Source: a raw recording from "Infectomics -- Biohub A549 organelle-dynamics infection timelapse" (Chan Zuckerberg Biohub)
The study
A collection of live timelapses of A549 human lung adenocarcinoma cells carrying fluorescent organelle reporters, filmed on a combined label-free and light-sheet microscope, to follow organelles with and without flavivirus infection. With this marker, nine fields of uninfected cells (well A2) and nine of Zika virus at MOI 5 (well B2) were filmed.

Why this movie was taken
It is one uninfected control field, with no virus or vehicle added; it was not chosen for any event. Top panel: fluorescence, green = TOMM20 (mitochondria), magenta = mCherry viral infection sensor. From general knowledge, not the record, such sensors are anchored in the endoplasmic reticulum and move into the nucleus once cut by the viral protease. Bottom panel: label-free phase of the same field, one plane. 55 frames, 30 min apart, from 3 to 30 h after the other wells were infected (taking the archive's time as the first frame); 0.186 µm per pixel. Fluorescence is a projection that may not span the full cell depth, with gamma 0.7 and fixed contrast; the brightest parts can saturate. Bleaching, drift and focus are uncorrected. Fields of one well may overlap.

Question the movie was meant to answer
Without virus, how do cell shape and number, the mitochondria and the sensor's distribution behave over about 27 h?

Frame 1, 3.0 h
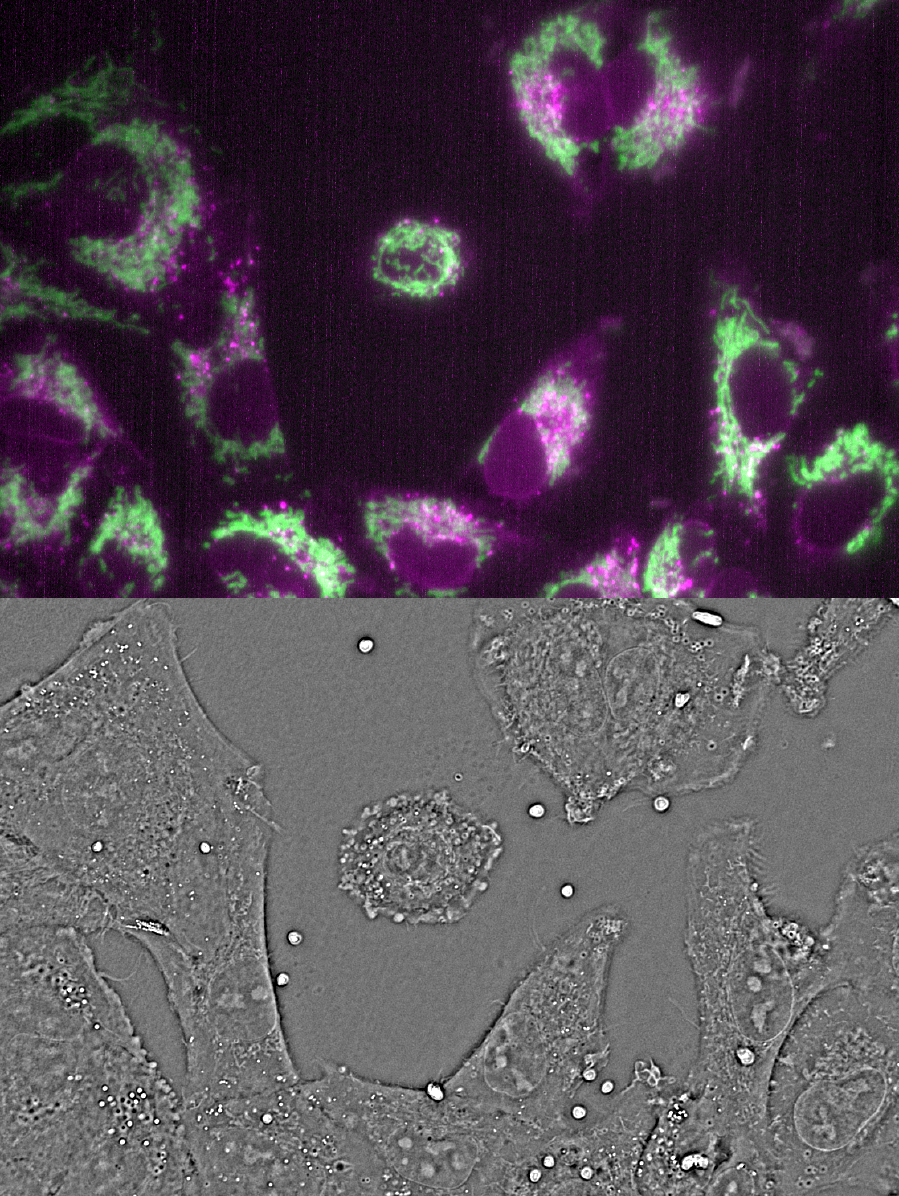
These are A549 lung adenocarcinoma cells, an adherent, migratory and dividing epithelial line. TOMM20, a receptor of the protein import complex in the mitochondrial outer membrane, outlines mitochondria that motors move along microtubules and that fuse and divide continually. The viral sensor should stay out of the nucleus, probably on the ER, until a flavivirus protease cuts it. With no virus here, the movie tests how much shape, number, mitochondria and sensor vary on their own.

The culture is subconfluent: spread cells touch along the lower and left parts of the field and border open substrate into which they could migrate or divide. Most look healthy, with flat margins, clear nucleoli and filamentous mitochondria massed beside the nucleus, often on one side. One isolated cell is compact, with a knobbly edge and mitochondria encircling and overlying its nucleus; it may be poorly spread, or recovering from division or stress. In the upper group, two adjacent nuclei lie between two mitochondrial masses, suggesting a binucleate cell or closely apposed sisters.

The sensor already shows a diffuse nuclear signal, strongest in the tapered central cell, plus perinuclear puncta, perhaps mCherry accumulating in lysosomes. Nuclear signal alone therefore cannot mean infection; the baseline differs from cell to cell.

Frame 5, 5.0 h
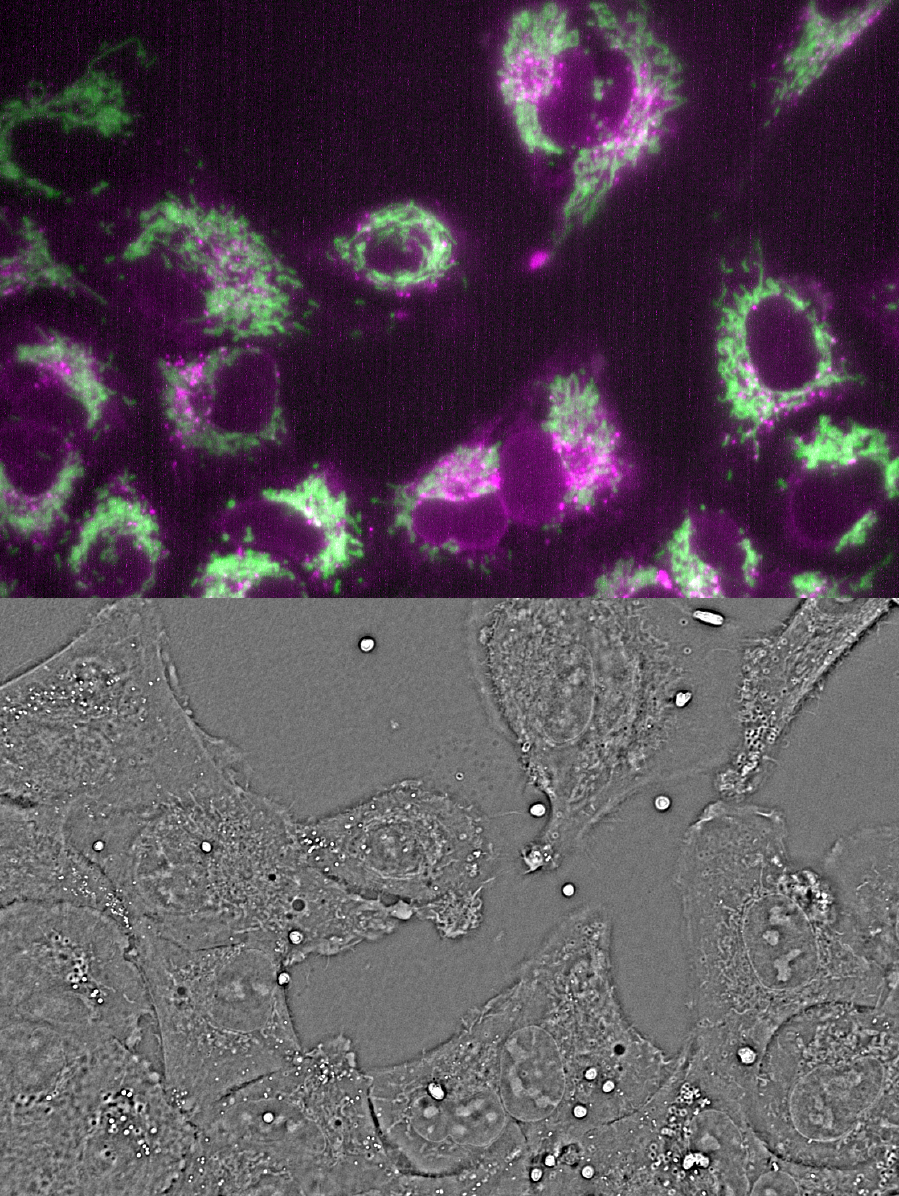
The cells are remodelling their contacts and spreading, with no division or death visible. The compact cell has flattened: its knobbly margin smoothed, its outline became oval, and its mitochondria drew out into longer filaments circling the nucleus. That favours poor spreading or recovery over lethal stress. A left-hand neighbour moved toward it and, from about 4.5 h, pushed a ruffled protrusion into the open substrate below it, probably driven by actin assembly. The cleft among the left-hand cells has closed too.

The tapered cell and its lower neighbour now have abutting nuclei, with mitochondria massed on opposite sides. Crowding could do this; fusion cannot be excluded, as no clear boundary separates them. The upper group has extended a tail, mitochondria entering its base and sensor concentrated at its tip. The tall right-hand cell has broadened, its mitochondria now ringing the nucleus.

Nuclear sensor persists without a clear switch in any cell, and a faint rim around the paired nuclei fits ER-continuous nuclear envelope.

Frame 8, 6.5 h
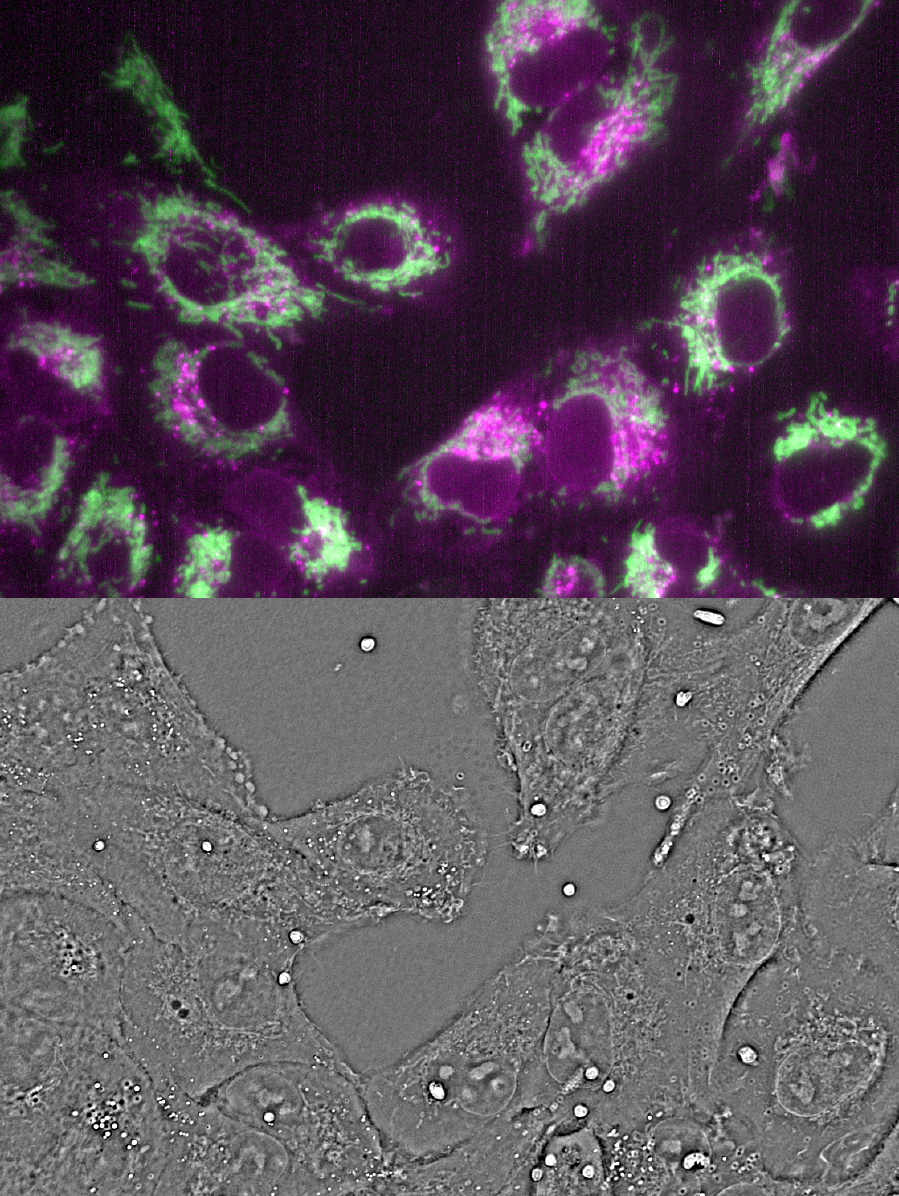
A cell at the upper left edge has probably divided. It was flat at 5.0 h, rounded up with retraction fibres around it at 5.5 h, and was flat again by 6.0 h with a beaded margin. Its single mitochondrial mass has become two, now moving apart, as expected if cytokinesis shared the network between daughters. No clear chromosome plate or furrow was caught, so transient rounding remains possible. Its mitochondria looked faint while it was rounded, likely because the cell rose out of the imaged depth.

At the lower edge another cell may be dividing: its mitochondria are in scattered pieces at 6.0 h, and by 6.5 h it is a thick, sharply outlined body with sensor puncta inside a ring of mitochondria. It is cut off, so this stays a guess.

Elsewhere, migration is closing gaps. The tall right-hand cell pushed a ruffle into the cleft at 5.5 h and met the tapered cell by 6.0 h; its mitochondria now mass on that advancing side. The upper right cell sends a long process into the remaining gap.

The tapered cell has broadened, and its nucleus has separated from its neighbour's with a boundary between them, so crowding explains the earlier contact better than fusion. Two nuclei in the upper group are now distinct. The sensor shows no nuclear switch.

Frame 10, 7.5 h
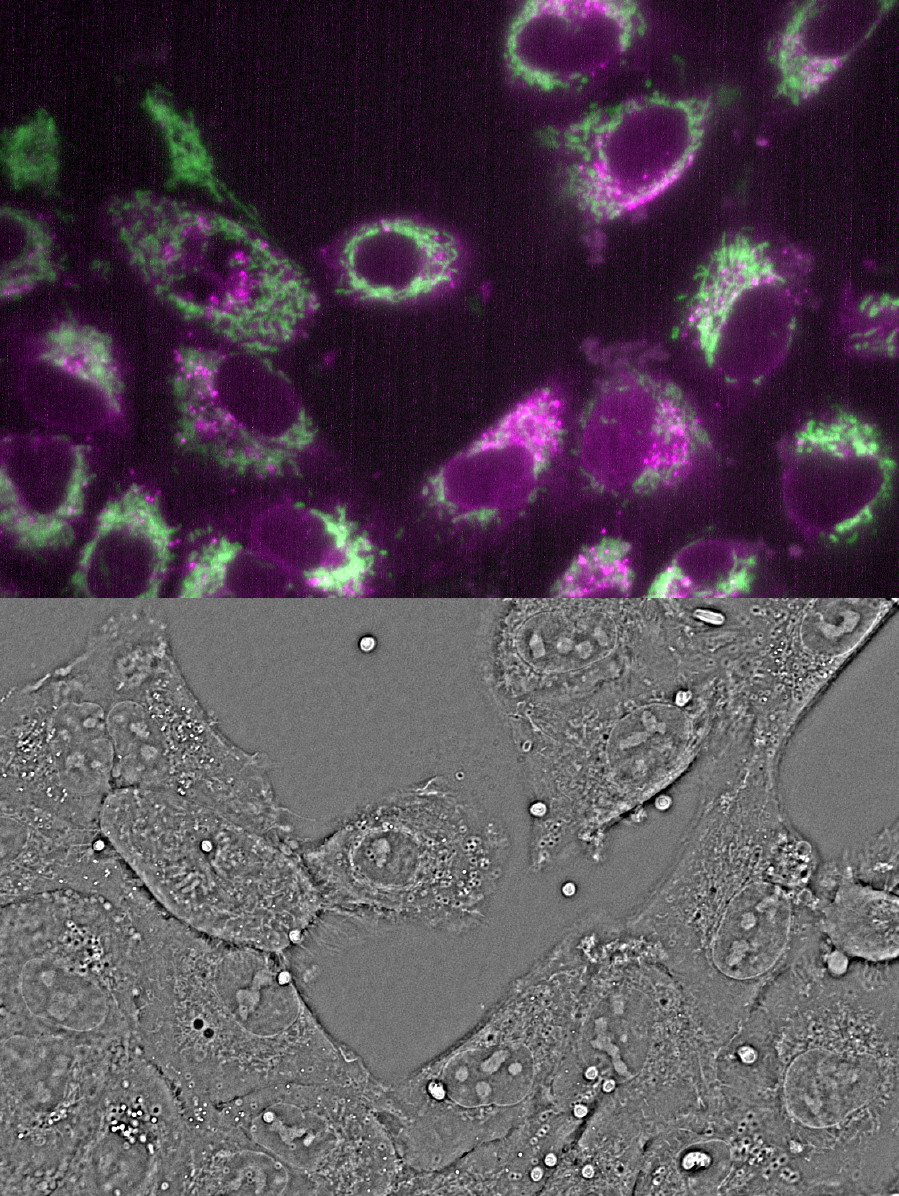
The left-hand neighbour of the formerly compact cell is probably entering mitosis. Between 7.0 and 7.5 h it pulled in its flat margin, leaving retraction fibres and a sharp outline, and its clear oval nucleus gave way to short, rod-like densities that look like condensed chromosomes. Its perinuclear mitochondrial filaments became shorter pieces spread through the cell, as expected if mitotic kinases promote fission and microtubules reorganise into a spindle. Sensor puncta now lie over the former nuclear area; envelope breakdown could allow this, whereas protease cleavage should give a diffuse nuclear signal. A rounded cell at the right edge may also be dividing, but is cut off.

At upper left, two neighbouring nuclei now lie between the two mitochondrial masses, strengthening the case for division there. The upper pair has parted into two cells, the lower one withdrawing its tail. The tapered cell ruffles into the gap, its ruffle carrying sensor but few mitochondria. No cell shows a sensor switch.

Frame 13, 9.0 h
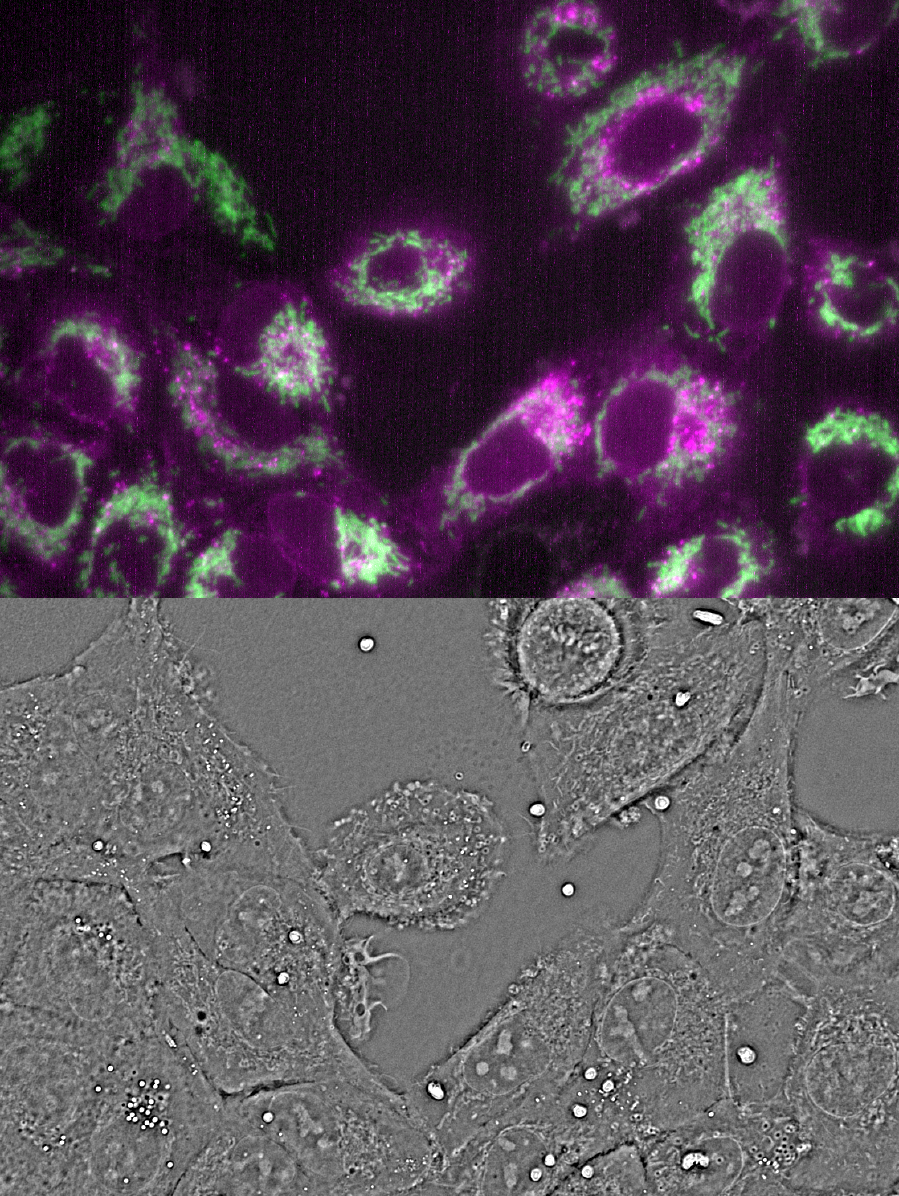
The left-hand cell has completed division, confirming mitosis. By 8.0 h its dispersed mitochondria had been split between two daughters, placing chromosome separation and cleavage within about 30 minutes, between frames. The daughters have respread without a gap, one pressed against the upper left group. Their mitochondria are regathering beside the nuclei, probably as interphase microtubules re-form. Sensor puncta that overlay each daughter's centre have moved aside, and a diffuse nuclear signal is back by 9.0 h. Sensor trapped as the nuclear envelope re-forms could contribute, so division itself may shape the uninfected baseline.

The upper cell of the upper right pair now enters mitosis: flat at 8.5 h, it is round at 9.0 h, with retraction fibres, condensed chromosomes centrally and fragmented mitochondria around them. The rounded right-edge cell has flattened around a clear nucleus, consistent with mitotic exit, though no sister is identifiable.

The formerly compact cell has rounded its outline and regained a beaded margin, its mitochondria shorter, yet it covers at least as much substrate as at 3.0 h. It has pulled in its elongated shape and loosened its contacts rather than lost its spreading. The tapered cell's ruffle has subsided.

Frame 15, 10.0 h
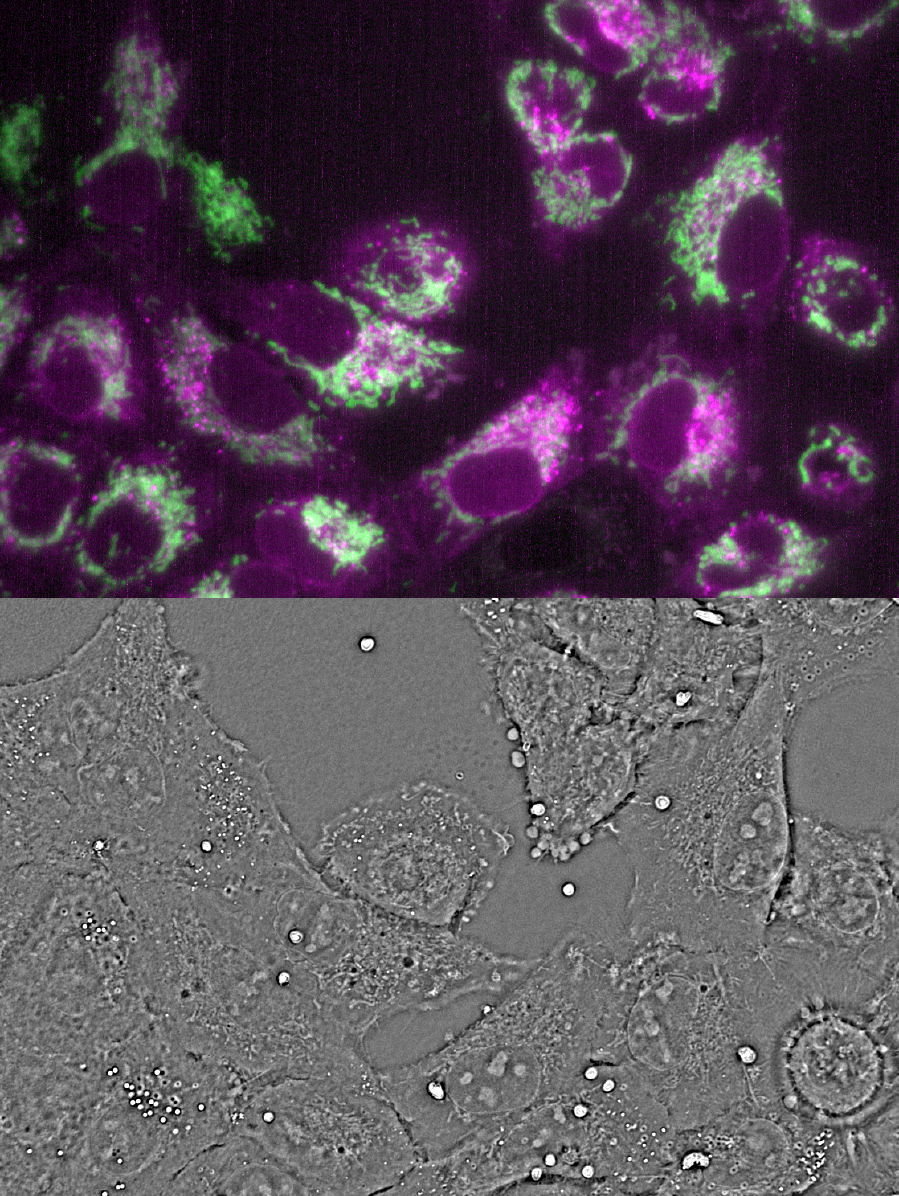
Mitosis has spread through the upper right group. The cell that was round at 9.0 h has split into two daughters by 9.5 h, just as its flat lower neighbour rounded up. By 10.0 h four respreading cells occupy the area, so the neighbour has most likely divided too, passing from flat to two daughters within about an hour. Small blebs on the group's lower margin fit cortical contraction and membrane retraction. Diffuse nuclear sensor is already visible in the lowest daughter, supporting its return soon after division. A flat right-edge cell rounded by 9.5 h, its mitochondria breaking into clumps; it is probably in mitosis, though no plate or furrow is visible.

One daughter of the earlier left-hand division is migrating into the open cleft. It extends below the formerly compact cell to meet the tapered cell's lower neighbour, which has itself become elongated and tapered; its mitochondria spread ahead of the nucleus, probably along microtubules. The formerly compact cell stays spread, its mitochondria shifting over the nucleus.

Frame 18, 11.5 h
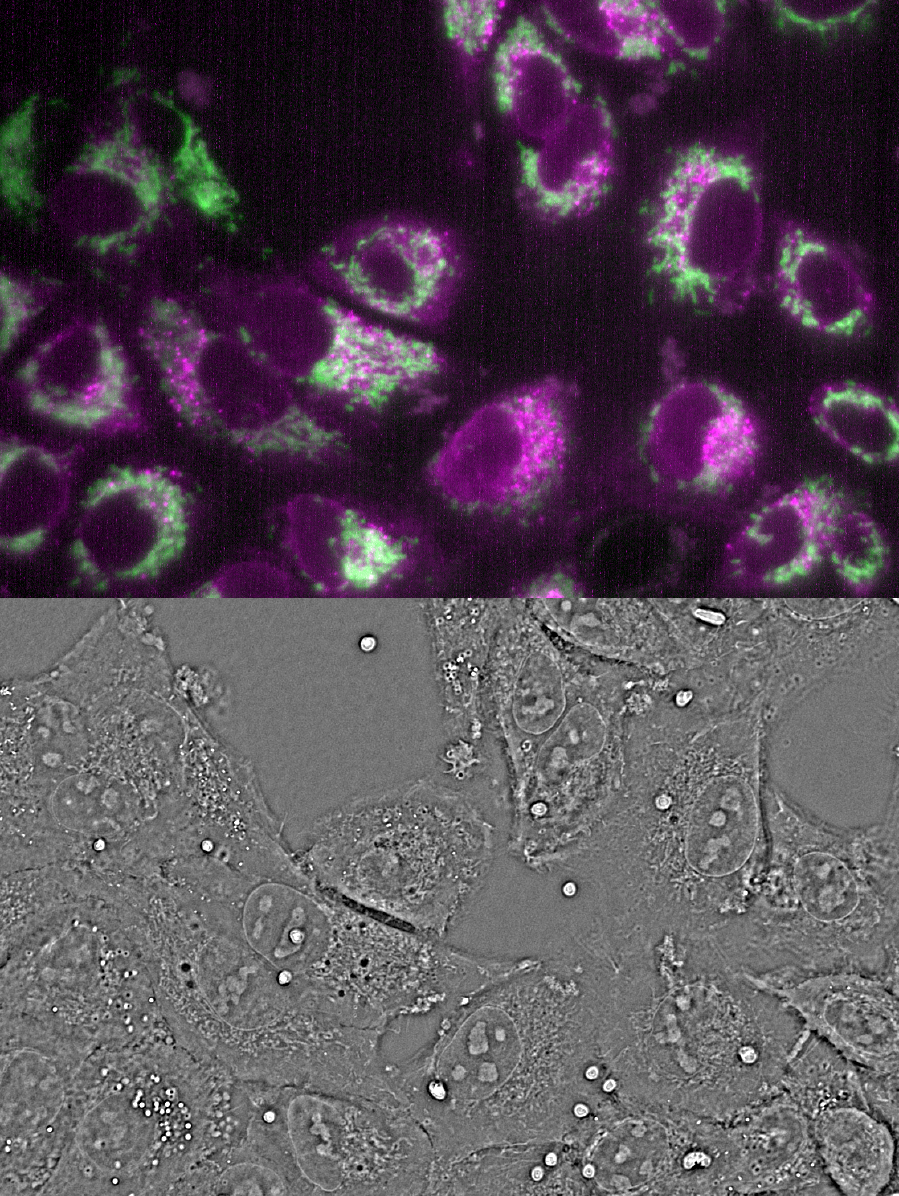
The rounded right-edge cell has now divided, confirming that its rounding at 10.0 h was mitotic. At 10.5 h it is two bodies, the upper heavily blebbing, with mitochondrial clumps shared between them. The blebs fit high cortical tension during cleavage. By 11.0 h the daughters are reattaching, and by 11.5 h the upper one has a clear nucleus, with mitochondria curving around it as longer filaments. That nucleus holds little sensor an hour after cleavage, but the mother's nucleus was just as dim at 8.0–8.5 h. The daughter has therefore returned to its mother's level, which points to expression differences between lineages rather than a missing post-mitotic signal.

The upper right daughters have settled into interphase, with outlined nuclei and distinct nucleoli. Two stay closely apposed, their mitochondria mostly on the sides away from the contact. A neighbour has sent a mitochondria-bearing process down beside them.

The tapered cell's lower neighbour has become more compact, its nucleus rounder. Below the pair, a cell with both markers almost absent, its nucleus and nucleoli plain in phase, shows that expression varies widely, so dimness alone need not mean mitochondrial loss. No cell shows a clear sensor switch.

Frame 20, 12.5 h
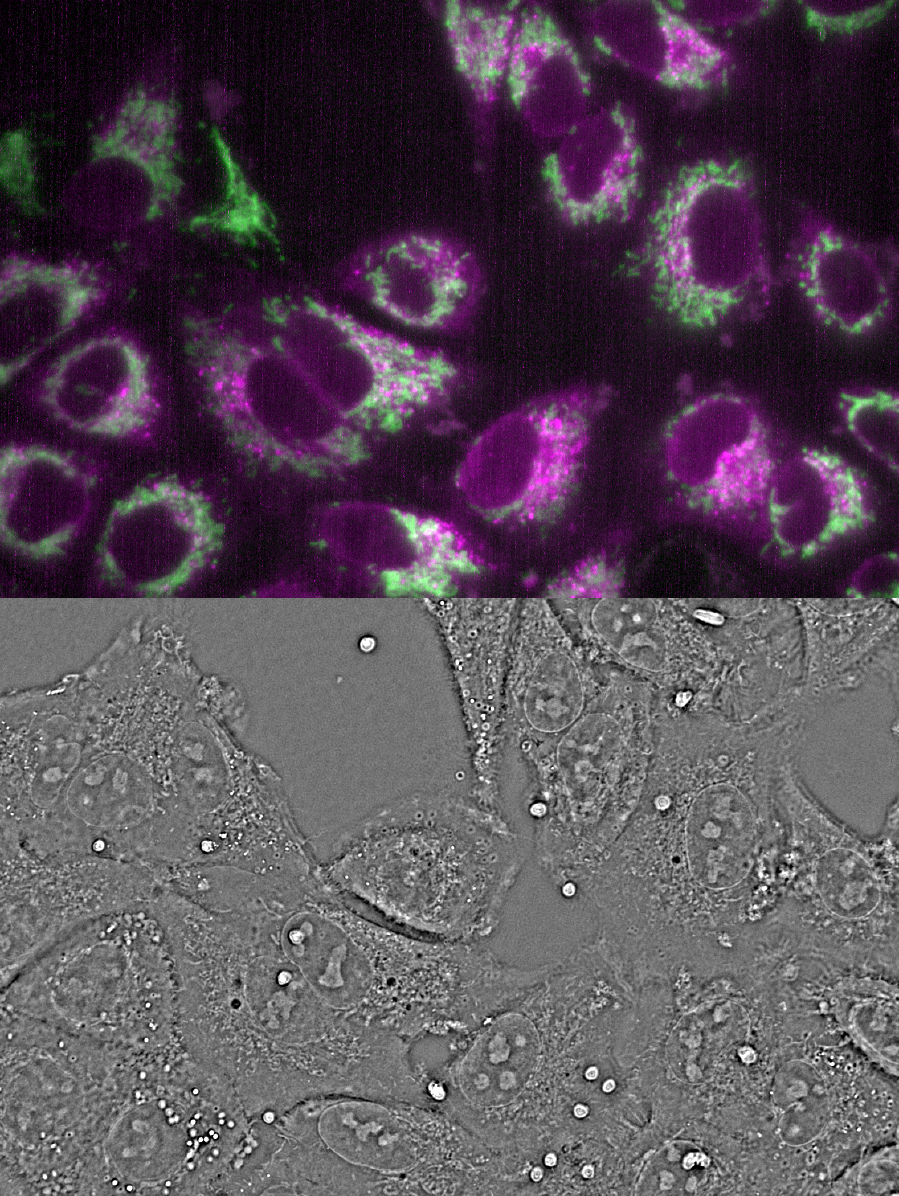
The cells are moving as a loosely coupled sheet, without a visible new division or death. Many shift together while the tall right-hand cell barely moves, so this is migration rather than stage drift. Beside the upper right daughters, a neighbour replaces its ragged end with a long, tapered process that nearly reaches the formerly compact cell, which is also advancing. The lower daughter withdraws its tail and parts slightly from its sister.

The cell below the formerly compact one is pressed so closely against its left-hand neighbour that their nuclei flatten along a shared face. A thin line of sensor between them fits two nuclear envelopes with intervening ER. Mitochondria remain mainly on opposite sides, so crowding is likelier than fusion, though fusion isn't excluded.

At upper left, a sensor-bearing cell gathers mitochondria toward its free margin. It lies between two TOMM20-rich, sensor-poor cells, whose shared expression supports their being sisters. The right-edge daughters have separated. No cell shows a sensor switch.

